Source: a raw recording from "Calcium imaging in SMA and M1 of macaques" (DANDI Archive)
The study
The authors image projection neurons in deep layers of the supplementary motor area (SMA) or primary motor cortex (M1) of rhesus macaques, at rest or while they reach to touchscreen targets for reward. AAVs deliver the calcium indicator GCaMP6f; a head-mounted one-photon miniscope images through an implanted gradient-index lens.

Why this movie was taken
It is one of many recordings collected to compare activity across conditions; nobody chose it for what it shows, and it may be uneventful. Awake female macaque Q, 5 years old, SMA, arm-reaching session; reach times are not in the file. GCaMP6f brightens as calcium rises with firing. Left: raw fluorescence, mostly out-of-focus glow. Right: same field, band-passed dF/F above each pixel's 25th percentile in this clip, black 0 to white +2.1% (asinh scale); active neurons appear as bright spots, fine speckle is noise, and tissue movement can also outline vessels or steady spots. Recorded at 10 Hz, 3 raw frames averaged per frame (0.3 s); 200 frames, 0 to 59.7 s, an excerpt around one randomly chosen event from the authors' table. One dropped camera frame was replaced. No motion or bleaching correction. Scale not recorded; the view may be rotated or mirrored.

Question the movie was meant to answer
Which SMA neurons, if any, change calcium during a reaching session, when, and are they active together or in repeating sequences?

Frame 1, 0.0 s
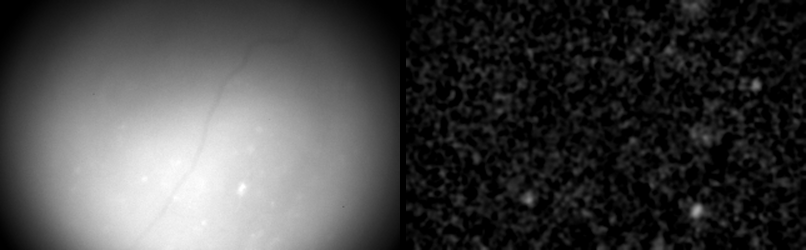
The movie films deep-layer projection neurons in the supplementary motor area, a region that in other work helps prepare and sequence voluntary movements, with axons to motor cortex, striatum, brainstem and spinal cord. When such a neuron fires, voltage-gated calcium channels open and GCaMP6f brightens. The signal rises within about a tenth of a second but takes several tenths to fade, so bursts register better than single spikes. The recording asks which neurons change calcium during a reaching session, and whether they do so together or in order. Reach times are missing, so no change can be tied to a movement.

At the start, most of the population is near its own baseline. A few compact, soma-sized sources stand above it, widely separated, with a weaker, diffuse patch among them that may be a deeper cell or neuropil. These neurons were probably already active, or are still clearing calcium from earlier firing; one frame cannot say which, or whether they are linked. The brightest cell in the raw view is not raised in dF/F, so its brightness probably reflects strong indicator expression, a shallow focus position or steady calcium. A blood vessel, dark because haemoglobin absorbs light, crosses the field and offers a landmark for brain motion.

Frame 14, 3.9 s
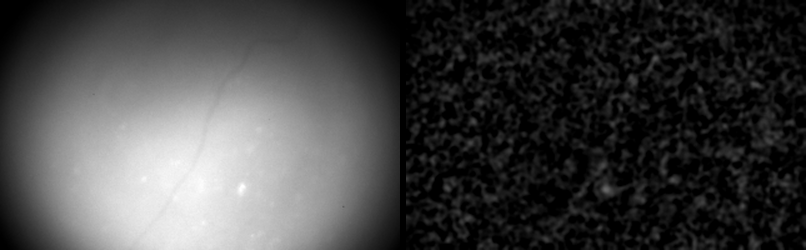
The initially active neurons go quiet one by one rather than together. The lower-left cell and the diffuse patch are no longer distinct by 0.6 s, so their firing had probably already ended and calcium was being cleared. The cell nearest the lower edge stays raised through 1.8 s but is gone by 2.7 s. GCaMP6f from one brief burst would probably have faded sooner, so this neuron likely kept firing before stopping. The upper-right cell weakens unevenly and disappears after 2.7 s.

Meanwhile, other neurons rise weakly and briefly: one toward the middle of the field at 0.6 to 1.2 s, another beside the brightest raw cell at 1.8 s, and a third near the vessel at 3.9 s. The vessel stays in place, so large brain shifts are unlikely to explain these changes. Activity thus passes among scattered cells with staggered timing, but a single pass cannot show a repeating sequence, and the faintest rises are close to noise.

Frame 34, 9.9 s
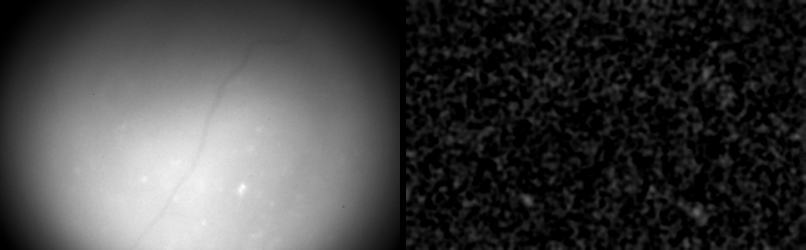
Activity stays sparse, and neurons that fired earlier begin to fire again. The near-vessel cell is still raised at 4.8 s, when a second cell, at the lower left, has joined it; its position matches the lower-left cell active at the start. The overlap is brief: both have sunk to about noise level by 6.0 s, probably as firing stopped and calcium was pumped out. The lower-left cell is clearly bright again from 8.1 to 9.0 s, but the near-vessel cell is not. By 9.9 s the lower-left cell is weaker, and a neuron below and beyond the brightest raw cell is rising. It lies exactly where the lower-edge cell was active until about 2.4 s, so this is a second bout of that neuron. One overlap followed by solo returns does not suggest a fixed ensemble or sequence.

The vessel also brightens along its length at 4.8, 7.8 and 9.0 s, probably from small tissue shifts or changes in calibre or blood absorption, so the earlier reassurance about motion covers only large shifts. The lower-left cell is absent at 7.8 s and outlasts the outline at 9.9 s, which favours real calcium signals.

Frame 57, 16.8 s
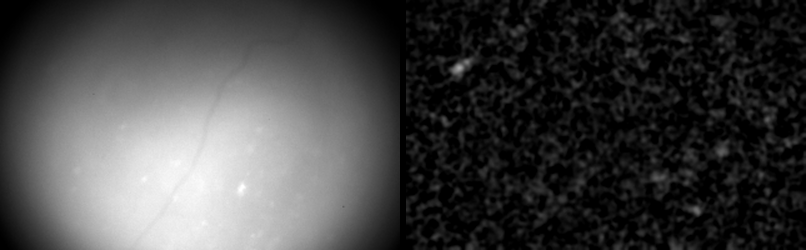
The population becomes more active, with several neurons overlapping without sharing one time course. The cell below the brightest raw neuron stays raised from 9.9 to 14.4 s, longer than one brief burst would explain, and its calcium peaks at 11.1 s and again at 13.8 s. It therefore probably fired at least two bursts before falling close to noise at 15.6 s; a weak rise follows at 16.2 to 16.8 s. The lower-left cell brightens again at 11.1 to 11.4 s after a dip, which suggests a new burst.

From 12.6 s a cell farther right has joined in, with diffuse patches at 13.2 s that may be deeper cells or neuropil. An upper-left cell is weakly raised at 11.4 to 11.7 s and clearly active by 14.4 s. These two then diverge: the right cell weakens, recovers at 15.6 s and weakens again, while the upper-left cell dips at 15.6 s and is strongest at 16.8 s. Shared input could recruit them loosely, but this is not synchrony or a demonstrated sequence.

The vessel outlines itself at 12.3 s, making a spot on it ambiguous; at 13.2 s the outline is absent, so the compact rises there are probably calcium.

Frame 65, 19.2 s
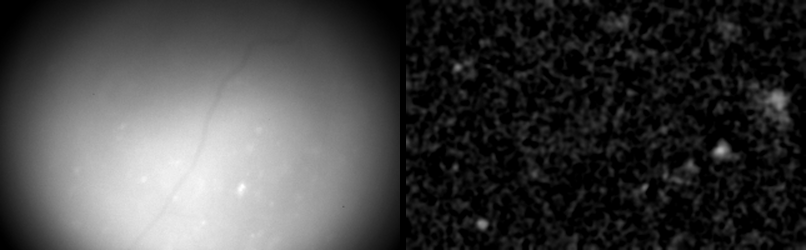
Two patterns of recruitment appear: one neuron is activated alone, then two sources at the right rise together. A neuron at the far lower left, not seen before, is at noise level at 17.1 s and strongly raised by 17.7 s, then declines steadily but is still visible at 19.2 s. It lies several soma widths outside and below the lower-left cell of the earlier bouts, which stays near noise, so this is a different neuron. Its fast rise and slow fall fit a burst followed by calcium clearance, perhaps with a few later spikes; the compressed brightness scale also makes the fade look slower than it is. The upper-left cell, already active, stays raised through 18.3 s and then fades, so its firing was probably sustained.

The right cell, weak at 16.8 s and then lost in noise, is raised again by 18.9 s, as is a broader patch near the right edge, probably a deeper cell or neuropil. Both strengthen by 19.2 s, without a vessel outline that would suggest movement. Shared input could explain this joint rise, but one coincidence does not establish an ensemble.

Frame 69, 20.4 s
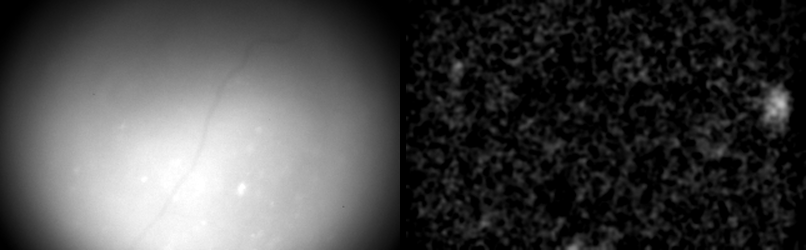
The two right-hand sources that rose together now separate, so whatever recruited them did not hold them in step. The right cell declines steadily from 19.2 s and is barely above noise by 20.4 s, as expected if its burst ended and calcium was being pumped out. The patch near the right edge instead strengthens until about 19.8 s and then stays high. GCaMP6f would probably have begun to fade by then without new spikes, so firing there likely continues. Its breadth could come from a deep cell, several cells or neuropil, or from one soma blurred by the lens periphery.

The far lower-left neuron has lost most of its signal by 19.8 s but keeps a weak residue to 20.4 s, longer than one burst should leave, so a few later spikes are likely. The upper-left cell also stays weakly raised, so its earlier fade was incomplete. A new source appears at the lower edge at 20.1 s and persists; it is cut off by the border, so a neuron is likely but unconfirmed. The vessel is not outlined, which argues against movement causing these changes.

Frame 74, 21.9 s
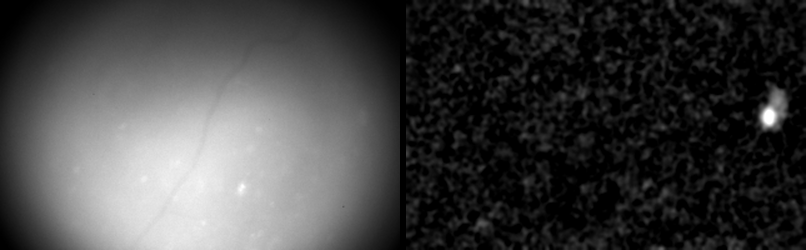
The patch near the right edge now proves to contain at least two sources, as a compact, probably in-focus neuron begins firing at its margin. This soma-sized spot emerges at 20.7 s, holds weakly at 21.0 s, jumps by 21.3 s and is strongest at 21.9 s, when a faint glow also appears there in the raw view. Such a stepped climb over more than a second suggests repeated bursts whose calcium adds up faster than it is cleared.

The diffuse part was raised well before this cell and weakens slightly as the cell climbs, so it is not simply light scattered from it. A deeper, defocused neuron or local neuropil is more likely; the sharp neighbour argues against the earlier idea that lens-edge blur explains its breadth. Shared local input could link them, but this is unproven.

Elsewhere the upper-left and lower-edge sources sink to about noise level, leaving activity concentrated at this one site.

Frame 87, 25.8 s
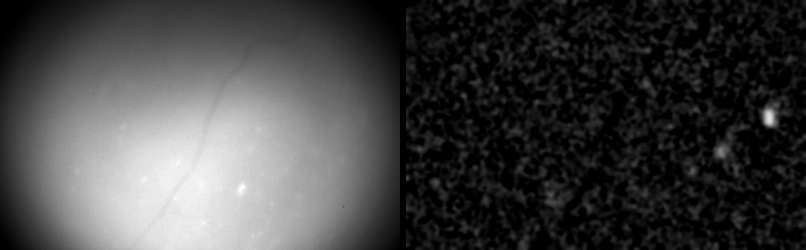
The compact neuron near the right edge has probably kept firing for several seconds and is only now winding down. It stays very bright through 24.6 s, far longer than GCaMP6f should take to clear after one burst, then shrinks slightly at 25.2 s and is clearly dimmer by 25.8 s. The display clips at such brightness, so the plateau could hide separate bursts or a slow decline.

Its diffuse neighbour fades earlier: the weakening that began about 21 s continues, and it is almost gone by 25.2 s while the compact cell is still strong. This supports two sources with separate activity, rather than scatter from one cell, though shared input at the start remains possible.

As this site quiets, another neuron, inward and below it, emerges faintly by about 25 s and strengthens by 25.8 s; its position matches the right cell active from 12.6 to 16.8 s and near 19 s, so this is a further bout of the same neuron. A lower-edge source is raised at 22.5 to 23.1 s, then sinks. The vessel is not outlined, so movement is an unlikely cause. One such handover is not evidence of a sequence.

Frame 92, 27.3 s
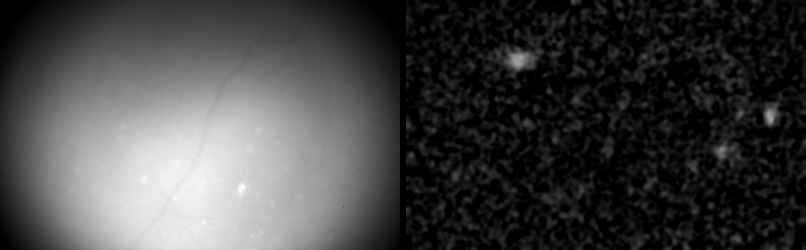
A neuron or deeper source at the upper left is newly recruited while the right-hand activity winds down. It is at noise level at 26.4 s, emerges at 26.7 s and strengthens through 27.3 s. A single brief burst would probably have peaked sooner, so this climb suggests continued firing whose calcium adds up faster than it is cleared. A bright core within a broad halo fits a slightly defocused soma, perhaps with surrounding neuropil. It lies several soma widths from the upper-left cell active from 14 to 20 s, so it is a different source and this is its first bout here.

The compact neuron near the right edge declines gradually but remains raised, consistent with calcium clearance plus perhaps a few late spikes. Its inward neighbour weakens by 26.1 to 26.4 s, recovers by 27.0 s and dips again, so it may be firing in small bursts, though these changes are near noise. The vessel is not outlined, arguing against movement. The new rise overlaps the old decline, without evidence that one drives the other.

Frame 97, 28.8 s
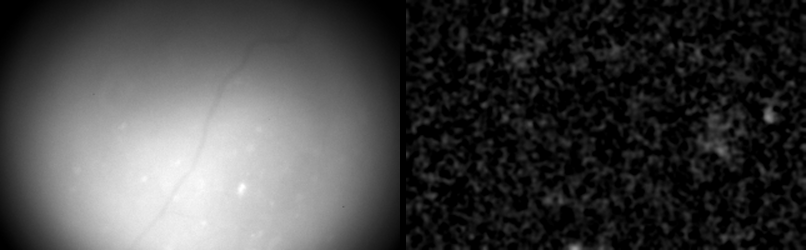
The upper-left source has stopped firing or nearly so. Its calcium signal falls steadily from its 27.3 s high to little above noise by 28.8 s, with no second rise. A fade over about 1.5 s fits GCaMP6f clearance after a burst train, perhaps stretched by a few late spikes and the compressed brightness scale.

As it declines, a neuron at the lower edge is recruited: it emerges at 28.2 s and is stronger through 28.8 s, when a small spot also appears there in the raw view. It may be the lower-edge source active earlier, but the border cuts it off.

The inward right-hand source changes character: its compact core weakens while a broader glow spreads around it from 28.2 s. Deeper neurons or neuropil therefore probably contribute, so the earlier reading of small bursts in one cell is less secure. The compact neuron near the right edge stays weakly raised, suggesting occasional further spikes. The vessel is not outlined, and these staggered changes again show turnover rather than synchrony.

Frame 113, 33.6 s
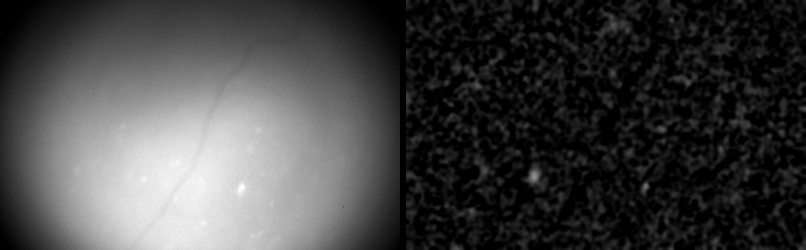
A deep or defocused source at the right fires strongly and then falls silent, after which activity moves to smaller neurons on the other side of the field. The broad glow that was building at 28.8 s becomes a bright, rounded source by 29.7 s, then fades through 31.2 s and is at noise by 32.1 s, as expected if firing stopped and calcium was cleared. It lies slightly away from the earlier compact core, which supports two separate sources there. The compact neuron near the right edge finally ends its long bout by about 30.3 s, and the lower-edge source is already quiet by 29.7 s.

A compact neuron toward the left edge emerges at 30.3 s and stays raised through 32.7 s, probably through repeated firing. An upper-left source rises briefly around 32.1 s. By 33.6 s the left neuron has faded and another, closer to the middle, is active. The brightest raw cell also rises weakly at 32.7 and 33.6 s, though slight movement of so bright a spot could mimic calcium. This is more turnover, not an established sequence.

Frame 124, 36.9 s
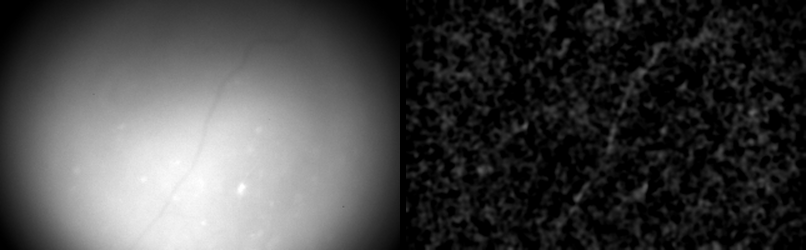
The active neurons wind down over this interval, leaving the population close to baseline. The neuron between the left edge and the middle stays strongly raised through about 35.1 s, weakens at 35.4 to 35.7 s and is at noise by 36.3 s. That plateau of over a second suggests continued firing, followed by calcium clearance. A diffuse patch near the upper edge, beside the vessel, is raised at 33.9 to 34.2 s and then fades; it is far from the upper-left cell active near 32 s, which is already quiet, and may be a deep cell or neuropil.

The compact neuron toward the left edge, active a few seconds ago, may fire again: a small, weak spot at its position comes and goes between 34.8 and 36.9 s. A broad glow left of the vessel at 34.8 to 36.3 s could be neuropil or deep cells, but it overlaps the vessel's changes.

The vessel outlines itself from 35.4 s and most fully by 36.9 s, probably through slight tissue movement or altered calibre or blood absorption. The brightest raw cell remains raised only as a narrow sliver on one flank, smeared by 36.9 s, while the tissue sits slightly displaced, so movement is now the likelier explanation for its earlier rise.

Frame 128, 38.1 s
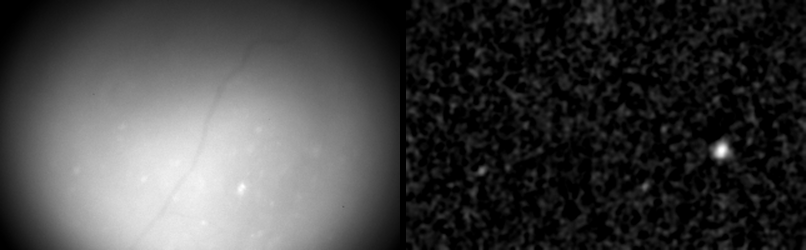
One neuron near the right side now fires strongly while the rest of the population stays close to baseline. It is at noise level at 36.9 s, faint at 37.2 s, and jumps by 37.5 s. It then roughly holds through 37.8 s and climbs again by 38.1 s, when a small spot also appears at its place in the raw view. This step, pause and step suggests at least two bursts, the second adding calcium before the first was cleared. Its compact shape fits an in-focus soma, and its position is that of the right cell active from 12.6 to 16.8 s, near 19 s and again from about 25 s, not the right-edge neuron that fired for several seconds. This neuron therefore fires repeatedly, at irregular intervals.

The vessel outline fades by 37.5 s and is gone by 37.8 s while this neuron keeps brightening, so movement cannot explain its rise. The neuron toward the left edge is weakly raised at 37.8 to 38.1 s, possibly a few spikes, but this is too faint to call co-activation. The brightest raw cell keeps a small rise without the vessel outline, but the tissue is still slightly displaced sideways, enough to produce such a rise at so bright an edge, so calcium there is not shown.

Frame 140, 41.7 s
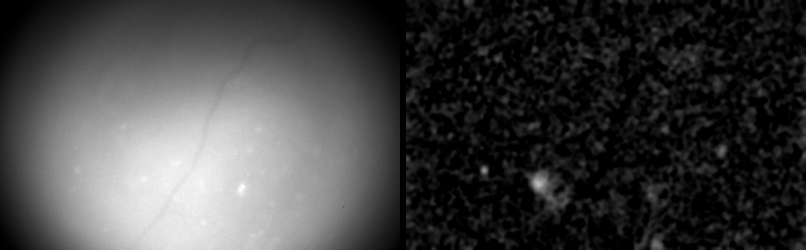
The population hands over again, from the right-hand neuron to sources below and left. The right-hand neuron's calcium falls from its high near 38.1 s to a weak residue by 40.5 s. It is still just visible at 41.7 s, a tail long enough to suggest a few late spikes. The compact neuron toward the left edge stays weakly raised throughout; GCaMP6f would have cleared after one burst, so low-rate firing is likely and the earlier doubt about its activity can be relaxed.

A source just beside the brightest raw cell emerges at 39.9 s, peaks at 40.2 s, then fades over about a second, as after a short burst. It is offset and broader, so probably a neighbouring cell; it lies several soma widths from the neuron that fired near 10 to 14 s and is not that cell.

Left of the vessel, a diffuse glow appears by 41.1 s and a brighter core beside it by 41.7 s. The core is off-centre, suggesting a strongly firing neuron next to deeper cells or neuropil; it sits about a soma width from the neuron active at 33 to 35 s, so it is probably its neighbour. The vessel is only faintly outlined around 39.3 to 39.9 s, before this rise, so movement is unlikely to explain it.

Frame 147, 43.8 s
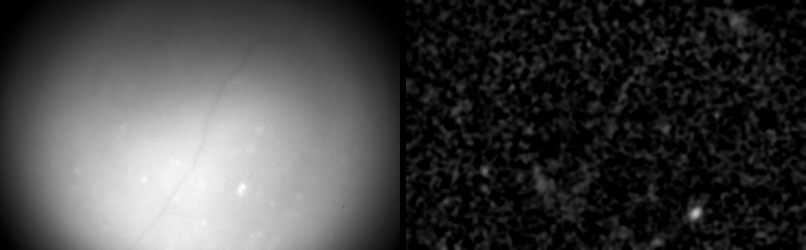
Firing shifts from the site left of the vessel to a neuron below and to the right of the brightest raw cell. The core left of the vessel holds through 42.0 s, then fades into its surrounding glow by 43.2 s, as expected if its burst ended and calcium was being cleared. The glow decays more slowly and is still faintly present at 43.8 s, which supports a separate deeper or neuropil contribution.

The neuron below the brightest raw cell is at noise level at 42.0 s, clearly raised by 42.3 s and strongest at 43.2 to 43.8 s, with a small dip between. That rise followed by maintenance suggests repeated firing. Its position is that of the lower-edge neuron active at the start and again from 9.9 to 14.4 s, so this is a third main bout of one cell. A source at the lower border, already raised, overlaps with it and flickers, so two cells are active together without sharing a time course.

A weak, compact rise beside the brightest raw cell at 42.3 to 42.6 s is offset from that cell's centre and probably belongs to the neighbour active at 40.2 s. The vessel is faintly outlined from 43.2 s, after the lower-edge neuron's rise, so movement is unlikely to explain it.

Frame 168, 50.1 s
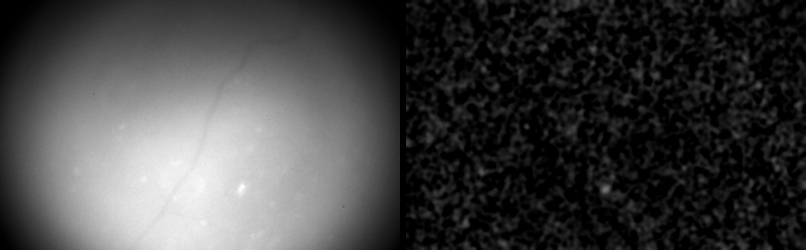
One more burst occurs left of the vessel, and the population then falls back toward baseline with only weak firing until a neuron near the vessel is recruited. At 44.1 s a bright source appears abruptly beside the fading glow and is gone by 45.0 s. It sits where the neuron active at 33 to 35 s lay rather than on the core of 41.7 s, so this is probably a second, shorter burst of that cell. The neuron below and to the right of the brightest raw cell loses its strong signal by 45.0 s, as expected if firing stopped and calcium was cleared. It is weakly raised again at 45.6 to 48.6 s, with gaps, probably from a few spikes. The compact neuron near the right edge shows only a brief, weak rise around 46.2 s.

A broad patch at the upper edge rises at 45.9 to 46.8 s. Deep neurons or neuropil could produce it, but the vessel looks darker than its surroundings at 46.8 s, so movement or a change in blood absorption is equally plausible.

From 49.8 s a compact neuron between the vessel and the brightest raw cell is active. The vessel outline seen at 49.2 s has faded by then, favouring calcium. Its position matches the near-vessel cell active at 3.9 to 4.8 s, so it has returned after a long silence broken by little more than a brief rise near 19.5 s and a faint one around 44.7 s.

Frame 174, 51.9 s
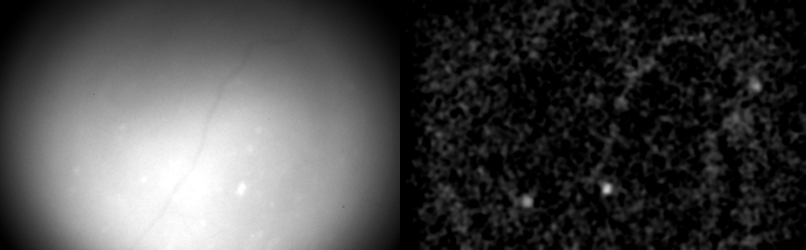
The neuron between the vessel and the brightest raw cell fires a strong burst, and other neurons seen near the start are then recruited one after another. Its calcium jumps by 50.4 s and is highest at 50.7 to 51.0 s, with a spot also visible in the raw view. It stays high through 51.6 s and is weaker by 51.9 s. That plateau suggests continued firing followed by clearance, although display clipping could hide an earlier decline.

The upper-right cell that was active at 0 s rises from 50.4 s and is highest near 51.3 s, and a diffuse patch below it follows by 51.3 s, probably deeper cells or neuropil. At 51.9 s the lower-left cell of the first twelve seconds appears abruptly, consistent with a new burst. The near-vessel cell also led the lower-left cell at 3.9 to 4.8 s, but both fire alone at other times, so two such successions could be chance. Shared input could explain the overlaps, but the onsets are staggered by up to about 1.5 s, so this is not synchrony.

The vessel outline grows from 51.0 s as the raw background brightens, so movement or altered blood absorption could contribute to the weak, diffuse rises. The main burst began before that outline and is therefore secure.

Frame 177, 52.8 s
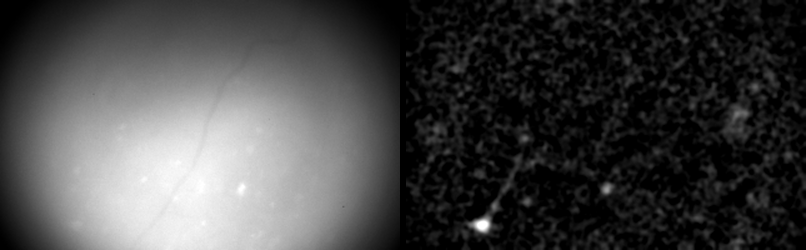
The far lower-left neuron that burst at 17.7 s fires again, so strongly that its calcium signal reveals a long process as well as its soma. The cell is indistinguishable from noise at 52.2 s, bright by 52.5 s and stronger at 52.8 s, when a spot also appears in the raw view. A thin, nearly straight process then stands out, strongest near the soma; its middle stretch is already faintly raised at 52.5 s, so no delay behind the soma can be resolved. It is most likely a dendrite invaded by back-propagating spikes, perhaps with a local dendritic calcium spike added, though an axon is possible. Which dendrite depends on how the lens faces the cortex, which is not recorded: a prism lens, as used in macaque premotor cortex, views the layers side-on (PMC8329299) and could lay an apical dendrite in focus, whereas a view along the cortical depth would favour a basal or oblique branch. The process runs clear of the visible vessel. A faint spot just beyond its far end may be another cell or a distal part of this one.

The lower-left neuron active at 51.9 s fades almost to noise, and the neuron near the vessel declines more slowly. The diffuse right-hand patch persists as the vessel outline vanishes, so calcium there is now likelier than movement.

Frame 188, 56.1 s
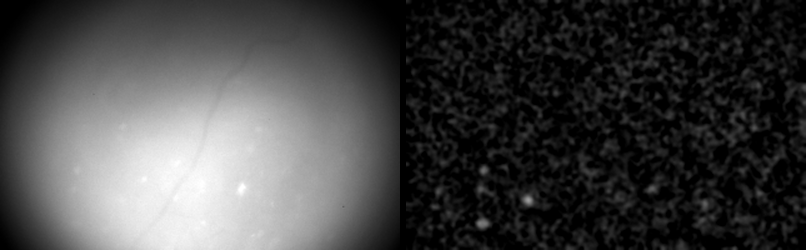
The strongly firing far lower-left neuron winds down, and its process loses detectable calcium well before its soma does. The process is patchy by 53.4 s and gone by 54.0 s, while the soma dims gradually and is still raised at 56.1 s. Thin processes clear calcium faster because they have more membrane per volume, but this one also started dimmer and so sank into noise sooner. The soma's tail of over three seconds suggests some later spikes. The spot beyond the process stays faintly raised with the soma to about 54.0 s and then forms a streak that comes and goes, so it could be a distal stretch of the process rather than another cell.

The compact neuron toward the left edge, last clearly active near 40 s, emerges again at 54.6 s above that soma and stays raised, suggesting low-rate firing. By 56.1 s the lower-left neuron that fired at 51.9 s is active again, without the vessel outline seen at 54.9 to 55.5 s. The neuron near the vessel and the diffuse right-hand patch have returned to noise, and the upper-right cell is briefly active again, from 54.6 to 55.2 s. Neighbours are therefore recruited successively, again without synchrony.

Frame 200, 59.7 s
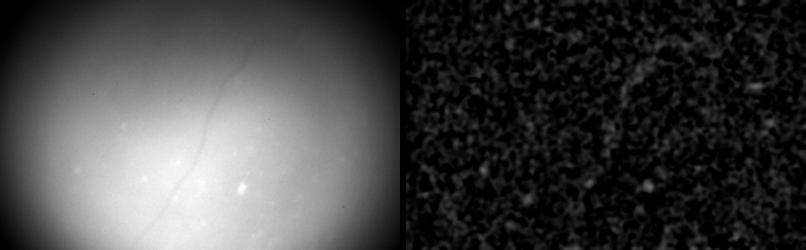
Activity moves from the lower-left neurons to the upper-right cell, and the clip ends with only weak firing. The lower-left neuron that restarted at 56.1 s is nearly at noise by 56.7 s, fitting a short burst, and is raised again at 59.1 s. The far lower-left soma stays weakly raised to 57.9 s, extending its tail to over five seconds and strengthening the case for later spikes.

The upper-right cell, active only two seconds earlier and also at 0 s, re-emerges at 56.7 s, stays modest through 57.9 s, peaks near 58.5 s and is weaker again, though still raised, at 59.7 s. This slow build suggests low-rate firing followed by a stronger burst; its changing outline is probably noise. The brightest raw cell brightens at 59.7 s, but the vessel is outlined then, so movement may contribute.

Over this minute, individual SMA neurons fire in separate bouts, many of them more than once, with occasional overlap. No population-wide synchrony or repeating sequence is evident, and any relation to reaching remains untestable.

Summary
Deep-layer SMA neurons send motor-related output to cortical and subcortical targets. Firing admits calcium, which GCaMP6f reports with a fast rise and a slower fade. Over this minute, activity stays sparse and moves among scattered neurons, several of which return. Cells at the lower edge, lower left and upper right, already active at 0 s, go quiet one by one. The lower-left cell fires again from 8.1 to 11.7 s, the lower-edge cell from about 9.9 s, and a right cell from 12.6 s. A different neuron, at the far lower left, bursts at 17.7 s. Near the right edge, a diffuse source rises at about 19 s. A compact neighbour joins at 20.7 s and stays raised until about 29 s, far longer than one burst would explain, so it probably kept firing. Bouts follow at the upper left (27.3 s), right (29.7 and 38.1 s), left of the vessel (33.0 to 35.4 s, then 41.7 and 44.1 s, probably from two neighbours) and lower edge (42.3 to 44.4 s). After a lull, the near-vessel cell of 3.9 s fires again at 49.8 to 51.6 s, overlapping the upper-right and then the lower-left cell. The far lower-left neuron then reveals its process at 52.8 s. Weak, scattered activity ends the clip.

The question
The movie answers this partly. It clearly shows individual neurons changing calcium at different times: compare the separate sources at 0.0, 20.4, 33.6 and 43.8 s. Many fire more than once, judged by position: the lower-edge cell (0.0, 11.1 and 43.8 s), lower-left cell (0.0, 8.4, 51.9 and 56.1 s), right cell (13.5, 19.2, 27.0 and 38.1 s), far lower-left cell (17.7 and 52.8 s) and near-vessel cell (4.2 and 51.0 s). Neurons overlap, notably at 13.2 to 16.8 s, 18.9 to 20.4 s and 51.9 s. Among 18 followed sources, however, overlap is no greater than expected if each fired independently, and onsets or decays usually differ. No order of recruitment repeats beyond chance: the near-vessel cell leads the lower-left cell twice (3.9 and 50 s), but each also fires without the other. One minute could miss a subtle sequence. Weak rises during vessel outlining, as at 59.7 s, are insecure, and the brightest raw cell's rise from 33 to 39 s follows a slight sideways tissue shift. Without reach times, no link to movement can be tested.

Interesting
1. A long process lights up with the far lower-left soma (52.5 to 52.8 s) and disappears first. It is probably a dendrite carrying back-propagating spikes, perhaps with local calcium spikes. I am fairly confident that it is a neuronal process, but not which kind, because the viewing angle is not recorded. The same cell's burst at 17.7 s shows at most a hint of it. Focal stacks or post-mortem tracing could identify it; faster imaging with higher resolution could test dendritic spikes.

2. Bout length varies widely, from brief events to about nine seconds near the right edge. This could reflect sustained motor or postural signals, or intrinsic excitability. Prolonged calcium elevation is secure; continuous spiking is only probable, because the display clips. Unclipped traces, spike inference and aligned behaviour would test it.

3. The compact right-edge neuron and its diffuse neighbour overlap but fade separately (20.7 to 25.8 s). Shared input onto a deeper cell or neuropil could explain this. I am confident of at least two sources, but unsure about common input. Source demixing and correlations over many sessions, or two-photon imaging, could help.

